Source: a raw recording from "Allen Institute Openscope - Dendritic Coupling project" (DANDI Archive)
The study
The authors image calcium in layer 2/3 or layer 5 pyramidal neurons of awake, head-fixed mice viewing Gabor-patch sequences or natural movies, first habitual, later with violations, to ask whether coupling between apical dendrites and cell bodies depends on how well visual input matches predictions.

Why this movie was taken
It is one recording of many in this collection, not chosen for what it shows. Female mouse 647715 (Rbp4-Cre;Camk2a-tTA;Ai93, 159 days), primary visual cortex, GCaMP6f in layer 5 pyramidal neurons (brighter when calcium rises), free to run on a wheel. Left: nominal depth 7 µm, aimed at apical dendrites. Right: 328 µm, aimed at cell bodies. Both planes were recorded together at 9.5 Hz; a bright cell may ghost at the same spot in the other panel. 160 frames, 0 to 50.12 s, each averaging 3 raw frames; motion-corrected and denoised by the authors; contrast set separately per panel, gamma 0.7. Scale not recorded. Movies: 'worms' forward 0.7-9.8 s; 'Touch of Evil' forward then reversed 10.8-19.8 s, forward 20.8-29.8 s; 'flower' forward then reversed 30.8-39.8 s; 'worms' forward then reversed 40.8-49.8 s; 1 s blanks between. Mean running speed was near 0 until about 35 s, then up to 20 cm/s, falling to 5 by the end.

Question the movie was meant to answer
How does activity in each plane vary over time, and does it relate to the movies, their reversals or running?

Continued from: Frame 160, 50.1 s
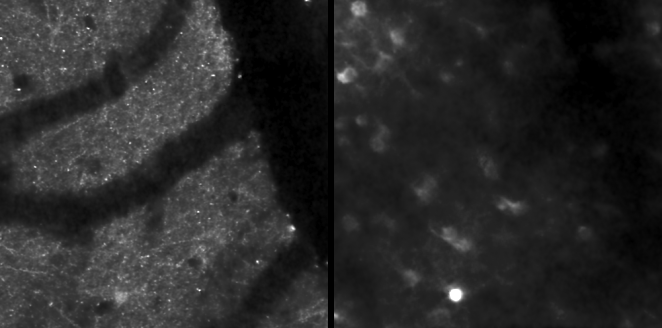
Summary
Layer 5 pyramidal neurons carry signals between a deep soma and an apical tuft near the pia, linked by back-propagating spikes and dendritic calcium spikes. GCaMP6f shows both compartments active in brief, staggered bursts. Somata took turns throughout, from the one bright at 0 s to the edge pair that flared repeatedly between 11.3 and 29.0 s. Tuft events came early as well as late: at 2.2-2.8, 11.3-12.6, 14.2 and 18.6-18.9 s, then more strongly at 29.3, 33.7, 34.4, 36.6 and 38.1 s, with smaller ones at 39.7, 41.6-42.9 and 47.0-48.9 s. Most faded within about a second. Several sets of branches returned as groups, each time with the same soma. One set lit with a far-side soma at 12.3, 29.3 and 36.6 s, and another with a ring-like soma at 14.2, 18.6, 34.4 and 39.7 s. Each set therefore probably belongs to one cell, interleaved with others in shared territory, although no trunk was traceable. Strong somatic bursts also occurred with little sampled tuft activity, as in the edge pair at 16.1 and 21.4 s and the round lower soma at 37.2 s.

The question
The movie answers this partly. Activity over time is clear: somata burst sparsely throughout, while tuft activity is episodic and greatest at about 29-39 s. Running does not explain that peak. The tuft was most active at 32.5-35 s with the mouse still, mean speed was near 1 cm/s until 37.5 s, and tuft activity fell as speed reached 20 cm/s. In another recording of this mouse, running almost continuously under a blank screen and Gabor patches, strong tuft events were also rare, although stimulus and plane differed. Reversal had no visible general effect: 35.3 s was active but 45.7 s quiet, and the timing of reversal within each clip is not recorded. Image content may matter. Two showings of 'worms' 40 s apart evoked more similar tuft patterns than most other pairs of times. A far-edge soma and its branch lit 0.8-0.9 s into both, and a lower soma and branch 1-2 s into both. 'Touch of Evil' gave no clear tuft repeat. Two passes suggest image preference but cannot prove it.

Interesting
1. Repeated pairings link somata to tuft branches. The far-side and ring-like somata rose with their branch sets far more consistently than when the traces were shifted in time. I am fairly confident that each pair is one neuron; tracing the trunks through the intervening depth would test it.

2. Coupling was asymmetric. The far-side soma's smaller bursts at 4.1 and 24.0 s left its branches dark. Other work in mouse visual cortex found that nearly all tuft events appear in the soma, while about 40% of somatic events, mostly small ones, fade before the tuft, and that visual stimulation and running left coupling unchanged (PMC6974354). Weak or low-frequency firing is a likely cause here, but large bursts without tuft signal, as in the edge pair, may mean those tufts lie outside the plane. Volumetric imaging of one sparsely labelled neuron would separate these.

3. Branch sets handed over within a second in shared territory (29.3-29.9 and 33.7-34.4 s). Because the sets recur separately, neighbouring tufts are probably engaged independently. One lower branch lit at 29.0 s without the soma it accompanied at 2.5 and 41.9 s, so it may belong to another cell or have responded locally. Correlating branches across the full session would distinguish these.

